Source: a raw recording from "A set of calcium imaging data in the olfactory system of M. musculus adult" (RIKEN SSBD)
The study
In vivo two-photon GCaMP imaging of the adult mouse olfactory system, from sensory neurons to mitral/tufted cells, comparing activity during nasal airflow and during odors.

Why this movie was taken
It is one trial of a series on mechanosensory (airflow) responses, not selected for what it shows. It films olfactory sensory neuron cell bodies in the olfactory epithelium; GCaMP (variant not recorded) brightens when calcium rises. Site and odor (identity unknown) are inferred from a folder name. Artificial sniffing, about one cycle per 0.6 s (inferred). Stimulus times are not recorded; odor onset at about 49 s is only inferred from other trials. Both panels show the same 509 x 24 µm strip, 0.66 µm per pixel. Top: fluorescence, fixed contrast, lightly smoothed. Bottom: dF/F against the mean of 42-47 s, 3 µm blur: black no change, red +18%, yellow +48%, white +90% or more, blue -15%, cyan -30%. 282 frames, 0.106 s apart, each the mean of 3 scans, covering 30.0 to 59.8 s of a 60 s recording. No motion or bleaching correction; airflow may move the tissue.

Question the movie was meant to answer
Does calcium in these cell bodies change during artificial sniffing or the probable odor period, and if so when and in which cells?

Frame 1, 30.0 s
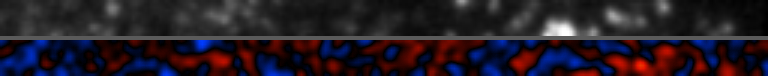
Olfactory sensory neurons are the nose's primary detectors: each bipolar cell sends a dendrite to the mucus, where its cilia carry receptors, and an axon to the olfactory bulb. In other work, odorant binding raises cAMP through Golf and adenylyl cyclase III and opens CNG channels. Calcium enters the cilia, calcium-activated chloride channels add to the depolarization, and spiking brings calcium into the soma through voltage-gated channels, which is mainly what somatic GCaMP would report. Airflow pressure can excite some of these neurons through the same cAMP cascade, so artificial sniffing might drive them without odor. Because each mature neuron typically expresses one receptor type, an odor should recruit only scattered cells.

At 30.0 s, before the probable odor period, the neurons show no clear shared calcium response. A few somata are bright against many dim ones, most strikingly one compact group at the strip's edge; this could mean higher resting calcium or simply more GCaMP. Relative to the later 42–47 s reference, small rises and falls are intermixed and mostly do not follow cell outlines, as noise or slight tissue movement would produce. One frame cannot show whether any cell follows the sniff cycle.

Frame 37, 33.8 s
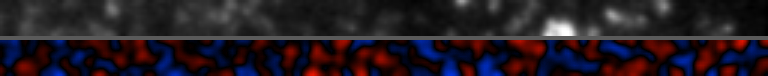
The neurons stay without any lasting calcium rise between 30.0 and 33.8 s, but their fluorescence pulses with the artificial sniff. Signal crests about every 0.6 s, rising within 0.1–0.2 s and falling over the rest of the cycle. The pulse is uneven between cells: one moderately bright soma next to a pair of somata swings roughly 15–25% from trough to crest and the pair about 10–17%, while an equally bright soma at the opposite end barely follows. Around the pair's lower flank, each crest reaches about 10% above reference and each trough returns close to it.

Airflow pressure could do this by briefly driving calcium into mechanosensitive neurons; in other work, olfactory sensory input locks to the sniff rhythm without odor, thought to be partly mechanosensation (PMC7378796). But air moving through the nose could also rock the tissue through the focal plane, and dim tissue pulses weakly in step, so this is a candidate rather than a proven response.

The same somata remain bright and the same ones dim, so those differences are stable, such as GCaMP level or resting calcium.

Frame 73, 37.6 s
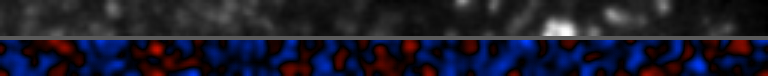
The sensory neurons keep pulsing with the sniff and hold a steady level beneath the pulse. Averaged over whole sniffs, signal across the strip stays within about 1% from 33.8 to 37.6 s, and even around the pair of somata it sags by less than 2%. Sparse moments such as 35.1 and 37.6 s look dim because they fall in the low part of the cycle; there is no slow loss of fluorescence to attribute to weaker drive or bleaching.

The pulse is still strongest over particular somata. The moderately bright soma and its neighbouring pair crest together each 0.6 s, whereas the bright soma at the opposite end stays nearly flat. Unequal mechanosensitivity could explain this, since airflow drive should differ from cell to cell. Tissue rocking in depth could too, because cells lying at different distances from the focal plane would change by different amounts. No calcium builds up from one sniff to the next, as would happen if each puff of calcium were cleared before the next arrived, or if the pulse were only movement.

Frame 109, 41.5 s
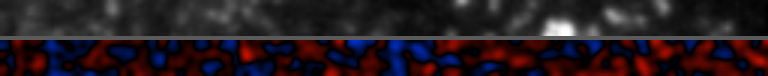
The neurons continue the same sniff-locked pulse, with no slow recovery or overshoot between 37.6 and 41.5 s. The strong moment at 40.2 s is the crest of a single sniff: signal is below reference at 40.1 s, the moderately bright soma then reaches about 14% above it and tissue around the pair about 11%, and all have fallen below reference again by 40.5 s. Averaged over whole cycles the strip changes by less than 1%.

Each rise is centred on the somata and gives a gain in brightness, with lateral displacement of only about 0.5 µm or less, so sideways shift explains little of it. A brief calcium pulse in airflow-sensitive cells would look like this, with fast onset and slower clearance. A change in depth of focus would also brighten a cell without moving it sideways, and the dim tissue that joins in more weakly could be out-of-focus neurons, responding processes or moving tissue. Without an airflow record or a calcium-insensitive label, these cannot be separated.

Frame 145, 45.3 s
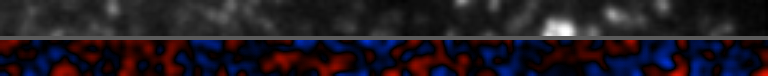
The sensory neurons still show no lasting calcium rise, and their sniff-locked pulse is now clearly a repeating one. The moderately bright soma next to the pair crests near 42.1 s, drops below reference by 42.3 s, crests again near 43.3 s after a weaker beat, and goes on at about 0.6 s intervals through 45.3 s. This is not one isolated spontaneous burst. From 42 s these frames contribute to their own reference, so any steady sniff-driven calcium is absorbed into the baseline; the rapid swings are not.

Repeat trials of this field show the pulse before the probable odor in the same somata and at the same phase. That repeatability makes noise impossible as the whole cause and means the sniff was delivered at fixed times in each recording. It fits cells with a stable airflow sensitivity, but stable depths in rhythmically moving tissue would repeat just as faithfully. Other somata of similar brightness change by only 1–3%, so the pulse is not a uniform flicker in illumination.

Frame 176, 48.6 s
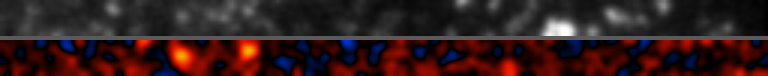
Two olfactory sensory neurons appear to fire, giving the first cell-specific and lasting calcium rise of the trial. Through about 48.3 s the strip shows only its sniff-locked pulse. From 48.4 s two previously dim somata, about 45 µm apart, climb, and by 48.6 s they stand roughly 35–40% above reference and brighten visibly in raw fluorescence. Each rise is compact, about the size of a cell body. A fainter third spot, about 30 µm from the brightest group, reaches about 20%, beyond its earlier fluctuation and probably the start of another response.

Near-simultaneous onset in separated cells suggests a shared stimulus. Two repeat trials of this field show the same two somata rising at the same moment, which excludes coincident spontaneous bursts. Odor remains the leading explanation: scattered recruitment fits receptor-specific cAMP signaling that drives spikes and somatic calcium entry. The sniff pulse runs through this moment without restarting, so artificial sniffing did not begin here. The onset is slightly earlier than the inferred 49 s and falls on the rising phase of a sniff, when new air, and odor with it, could be arriving.

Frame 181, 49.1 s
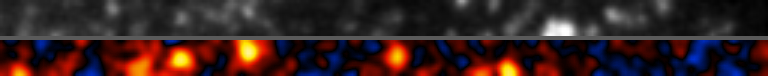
The sensory neurons are now in a scattered, building calcium response. The two somata that rose at 48.6 s stay elevated: one climbs fairly steadily to about 60–65% above reference, and the other dips briefly near 48.8 s, then reaches about 50–60%. At least four more cells join. The one about 30 µm from the brightest group jumps to roughly 50% by 48.9 s. A neighbour of the first two and a mid-strip cell rise more slowly, to about 30–40%, and a cell at the strip's far edge appears last, reaching about 40% only at 49.1 s.

The brightest group as a whole and the pair of somata show no comparable rise, which argues against tissue shift. Odor drive through particular receptors remains the leading explanation, with staggered rises perhaps reflecting different sensitivity, odor access or spike rates; in other work, odor-driven neurons in one imaging field also differ in latency and waveform (PMC9354957). The signal builds for nearly one sniff, as expected if somatic calcium and GCaMP integrate spiking. The sniff pulse continues unchanged, so newly started sniffing does not explain this.

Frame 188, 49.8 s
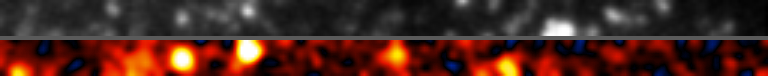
The responding neurons now diverge: calcium keeps building in the first two somata, while the others climb less far. One of the pair jumps to about 90% above reference or more by 49.2 s and stays there. The other remains near 60–75% until 49.6 s, then reaches a similar level by 49.8 s. In raw fluorescence both climb in steps about one sniff apart. The mid-strip cell and the slower neighbour fluctuate around 30–50%, and the cell near the brightest group levels off at about 50–65%. The far-edge cell holds near 35–40% and then steps to about 50%. A weaker spot beside the cell near the brightest group emerges at 15–30%.

Continued spiking probably brings in calcium faster than the two leading somata clear it. Receptor affinity could explain the difference between cells, but so could baseline GCaMP or spike rate. Their stepped climb would fit odor arriving anew with each sniff. However, these two somata already pulsed with the sniff before the odor period, so airflow-driven calcium or movement may shape the steps instead. Other responders, with little earlier pulse, show no equally clear steps.

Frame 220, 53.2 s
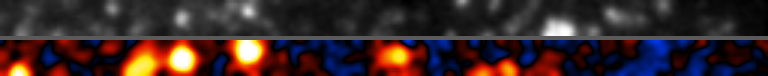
The responding neurons move from recruitment to peak calcium. The dF/F display saturates over both leading somata, but raw fluorescence does not: they keep climbing to a maximum near 51.5–52 s and have begun to ease by 53.2 s, still holding about nine-tenths of their peak rise. The slower neighbour becomes compact and reaches about 60–70% by 51.7 s, the mid-strip cell peaks near 70% at about 51 s and then eases, and the far-edge cell strengthens to about 75–85%. The cell near the brightest group behaves differently: already near its maximum at 49.4–49.9 s, it drifts down to about 35–40%, while the spot beside it grows to a similar level.

The response is wider than the strongest cells suggest. A bright soma beside the slower neighbour rises by about 15–20%, and a spot at the brightest group's edge by a similar amount; both also do so in repeat trials.

Calcium entry probably first exceeds clearance and then falls back toward it. The early decline in one cell while others climb suggests faster adaptation, perhaps through calcium feedback on cAMP signaling, or a briefer effective stimulus. Tissue-wide dimming cannot explain such opposite courses.

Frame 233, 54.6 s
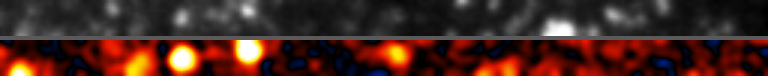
The responding neurons keep calcium raised, but most are already slowly losing it, with no strong new recruitment. The saturated dF/F hides this in the two leading somata; in raw fluorescence they fall from about nine-tenths to about four-fifths of their peak rise between 53.2 and 54.6 s. The far-edge cell fluctuates around 70–90% above reference, the mid-strip cell stays near 50% after its earlier higher peak, the slower neighbour slips unevenly from about 60% to 45%, and the cell near the brightest group eases toward 30%. Calcium entry now probably lags slightly behind clearance, through adaptation or weakening stimulation.

The sniff pulse continues beneath this, cresting at about 53.4, 54.0 and 54.6 s with the phase and strength it had before the odor period. It remains strongest over certain somata, including the leading two and several that gave no odor response, and weak in others that responded well. Pulsing with airflow and rising with the probable odor are therefore separable properties. Mechanosensory calcium could explain the pulse, but rhythmic movement in depth still could too.

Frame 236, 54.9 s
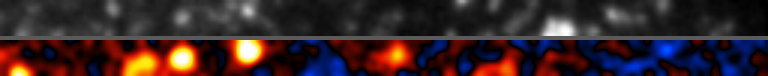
The responding neurons keep their calcium elevated while one sniff pulse falls from crest to trough. Both leading somata remain near or above 90%, and their saturated cores shrink together as the sniff pulse ebbs, on top of the slower decline already under way. This drop within 0.3 s is the falling half of a pulse seen in these cells since before the odor period, so it does not by itself mark the end of the odor response. The slower neighbour fluctuates around 40–55%, and the mid-strip and far-edge cells also stay raised.

Non-responding tissue, especially beyond the brightest group, goes from slightly above reference at 54.6 s to mostly below it by 54.9 s. The largest swing again lies over the moderately bright soma, from about 11% above reference to about 8% below. This soma has swung like this with every sniff since the start, so the fall is not odor suppression. It could be calcium clearing after an airflow-evoked pulse or the soma moving out of focus.

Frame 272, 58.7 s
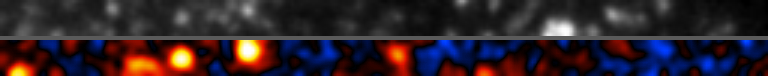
All the strong responders lose calcium gradually, without returning to baseline. In raw fluorescence the two leading somata fall from about four-fifths to just over half of their peak rise, although dF/F still saturates over one of them at most moments. The far-edge cell eases from about 75–80% to 55–60% above reference, the slower neighbour from about 50% to 35–40%, and the mid-strip cell from near 45% to about 35%. The cell nearest the brightest group falls furthest, to about 15–20% by 57.5 s and 10% by 58.7 s, while the small spot beside it persists near 20–30%.

Calcium entry now probably falls behind clearance, through adaptation or weakening stimulation; without a recorded odor offset these cannot be separated. Repeat trials show the same rise and decline in the same cells, so this is a stimulus-linked time course rather than drift in one recording.

The moderately bright soma swings between about 5–10% above and 8% below reference with each sniff, so its low moments are troughs, not a lasting fall. Its slow average decline of a few percent began before the odor period and is weaker in the repeats, a poor case for odor suppression.

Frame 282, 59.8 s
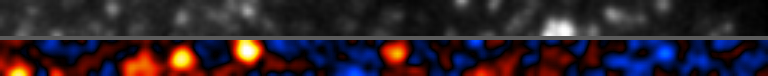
The responding neurons end the recording with calcium still raised but falling, so their recovery is not captured. Both leading somata retain only about half of their peak raw rise. Their saturated cores swell and shrink with the sniff pulse, and one core is lost by the last frames as dF/F there dips to about 60–70%. The far-edge cell holds near 50–65%, the slower neighbour is near 30–35%, the mid-strip cell fluctuates between about 20% and 40%, and the spot near the brightest group stays near 20–30%. Spiking probably continues with partial adaptation, although slow calcium clearance or GCaMP decay may help sustain the signal.

The moderately bright soma crests at 58.8 and 59.4 s and falls below reference between, in step with other pulsing somata, as it has from the first sniffs. That argues against odor suppression.

Overall, a scattered set of somata responded from about 48.5 s, consistent with odor. A separate pulse locked to the sniff ran through the whole recording and was concentrated in particular somata; whether it is mechanosensory calcium or rhythmic movement in depth remains open.

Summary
Olfactory sensory neurons turn odorant binding, and in some cells airflow pressure, into cAMP signals that depolarize them. The resulting spikes probably bring in most of the somatic calcium that GCaMP reports here. From 30.0 to about 48.3 s the neurons showed no lasting response, but fluorescence pulsed every 0.6 s with the artificial sniff. Certain somata swung roughly 15–20% from trough to crest while others of similar brightness barely changed. From 48.4–48.6 s two previously dim somata rose together, and by 49.1 s at least four more cells had joined them. Several weaker sites followed, while most neurons, including most of the brightest group, did not respond strongly. This sparse pattern fits receptor-specific odor drive. Raw fluorescence shows the leading somata peaking near 51.5–52 s and then losing about half of their rise by the end, although the dF/F display saturates. Other cells peaked between about 49.5 and 53 s and declined at different rates, perhaps through adaptation. Calcium was still raised at 59.8 s, so recovery was not seen.

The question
Largely answered for the probable odor, partly for sniffing. Calcium clearly rises in a few cells from about 48.5 s: 48.6 and 49.1 s show recruitment, 54.6 s the slowly falling response, and 59.8 s its incomplete decline. The strong responders are the two leading somata, their slower neighbour, the far-edge cell, the mid-strip cell and an early-peaking one near the brightest group, with a small spot beside it. The same cells respond in two repeat trials, the leading pair at the same moment, so spontaneous bursts are excluded. Odor is the likeliest cause: the sniff pulse neither starts nor changes there, although another change in flow is not excluded. For artificial sniffing, there is a clear 0.6 s pulse from the first seconds onward, visible as the crest at 40.2 s and the trough at 54.9 s. It is centred on particular somata, with the same phase and cells across trials. That makes mechanosensory calcium a serious candidate, but dim tissue pulses weakly too and movement in depth could mimic it. Without a period free of sniffing, any steady airflow response is hidden.

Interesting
1. Responders differ in time course: the cell near the brightest group peaks within about 1 s and loses most of its rise, while the leading pair peaks near 52 s and keeps about half. This could reflect receptor affinity, odor access or adaptation. I am confident of the difference, which repeats across trials, but not of its cause. A range of odor concentrations with recorded onset and offset would help.

2. Sniff pulsing and odor response are separable: several somata around and beyond the brightest group pulse with the sniff without an odor response, most odor responders barely pulse, and the two leading somata do both. This could reveal cells with different airflow sensitivity, or merely different depths in moving tissue. The two leaders pulse by a similar fraction before and during their large calcium rise, which favors movement but does not prove it. A calcium-insensitive co-label, or stopping the sniff, would separate them.

3. Resting brightness does not predict responsiveness: dim somata respond most, a bright soma near the slower neighbour rises only 15–20%, and the brightest group changes by about 5% apart from one spot at its edge. No strong responder lies well beyond that group. Receptor identity, odor access, GCaMP level or resting calcium could contribute, and with one small field chance remains possible. An odor panel over wider fields, with forskolin to drive cAMP directly, would test this.

